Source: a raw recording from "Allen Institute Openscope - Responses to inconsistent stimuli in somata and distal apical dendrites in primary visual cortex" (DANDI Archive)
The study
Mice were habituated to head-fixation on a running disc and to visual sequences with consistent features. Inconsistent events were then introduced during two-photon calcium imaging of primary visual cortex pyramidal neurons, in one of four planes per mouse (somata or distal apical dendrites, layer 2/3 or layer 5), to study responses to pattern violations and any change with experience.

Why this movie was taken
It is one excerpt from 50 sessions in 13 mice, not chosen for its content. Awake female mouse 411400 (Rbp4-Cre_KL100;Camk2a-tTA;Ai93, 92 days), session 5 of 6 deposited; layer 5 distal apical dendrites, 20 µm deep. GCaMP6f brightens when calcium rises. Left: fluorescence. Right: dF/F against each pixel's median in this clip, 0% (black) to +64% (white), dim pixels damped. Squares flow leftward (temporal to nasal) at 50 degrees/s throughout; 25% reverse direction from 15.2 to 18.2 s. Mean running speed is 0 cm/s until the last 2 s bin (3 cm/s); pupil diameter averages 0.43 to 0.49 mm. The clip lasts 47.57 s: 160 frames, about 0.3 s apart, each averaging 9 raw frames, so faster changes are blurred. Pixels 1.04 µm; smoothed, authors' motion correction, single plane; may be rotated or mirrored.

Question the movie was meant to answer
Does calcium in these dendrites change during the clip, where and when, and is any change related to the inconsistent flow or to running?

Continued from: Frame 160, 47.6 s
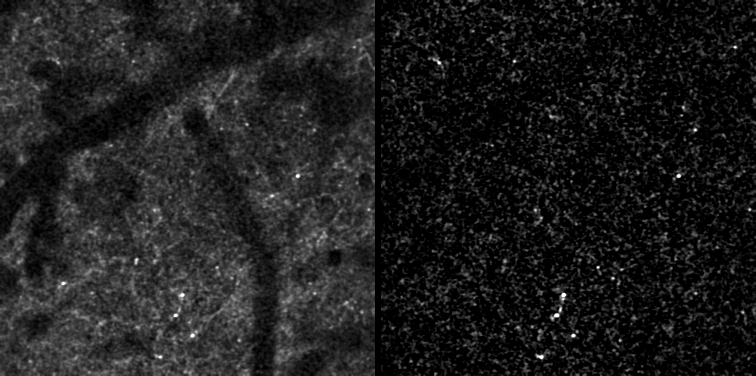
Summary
Layer 5 pyramidal neurons extend tufts into layer 1, where backpropagating spikes or local dendritic spikes, set against feedback input, can admit calcium. Here tuft branches fire in sparse, brief episodes, covering at most about 1% of the field, and most fade within 0.3 to 0.6 s. The same groups keep returning. A V-shaped pair with a curved branch about 110 µm away fires at 6.0, 11.7, 18.5, 20.3, 21.8, 24.2, 31.1, 35.6, 41.6 and 46.4 to 47.0 s. A widespread set spanning about 300 µm fires at 12.6, 26.3, 39.8, 43.7 and 46.4 to 47.0 s, and an edge cluster at 0.9 and 32.3 s. Other groups appear once or twice, as at 17.1, 30.2, 38.3 and 44.9 s. Each group is probably one tuft or a few co-driven ones invaded by brief bursts or dendritic spikes, since sibling tuft branches usually rise together in other work (PMC6974354); this thin plane cannot trace them to their parent cells. Slow brightening of the whole field is shared with the vessels and is not calcium.

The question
The movie answers partly. Calcium clearly changes, in scattered branches on both sides of the descending vessel and throughout the clip, with quiet between (2.1 to 4.5, 23.9 and 36.8 s). Strong branch events show no clear relation to the inconsistent flow: those at 17.1 and 18.0 s are no larger than many under consistent flow. The V-shaped set fires three times within 3.6 s of the reversal's end, which may be chance. The best-timed change is diffuse: from 15.6 to 17.1 s the mesh outside active branches is about 5% brighter, with many scattered points. A similar rise began with the reversal in a clip from a running mouse, but not in an earlier clip from this mouse, and shorter rises occur without reversals (35.0 s), so it remains a candidate. Running is not needed for wide events (38.3, 43.7 s). The largest number of sites and a 7 to 9% mesh rise fall in the running bin, but one bout cannot test running, nor one reversal a response.

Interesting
First, the V-shaped set fires about ten times, sometimes only in part (38.9 s). I am confident of the recurrence, less of whether it is one tuft or co-driven cells. Sparse labelling with volumetric imaging of tufts and somata would separate these.

Second, thick forked branches beside the descending vessel fade before the widespread set both at 26.3 to 26.9 s and at 43.7 to 44.3 s, while that set fires without them at 12.6 and 39.8 s. This suggests separate tufts driven in succession. Confidence is moderate, because two sequences are few and compartments of one cell can differ in calcium load; faster imaging of traced dendrites would test it.

Third, certain small points are active repeatedly and often alone: one beyond the descending vessel around 20, 28.4 to 29.0 and 38.3 to 39.2 s, another near the large vessel around 11, 18 and 45.5 s. They could be spines, crossing dendrites or boutons of labelled axons; spine signals uncorrelated with the dendrite are known in these tufts (PMC6974354). The recurrence is clear, the identity is not; structural stacks, or indicator restricted to soma and dendrites, would help.

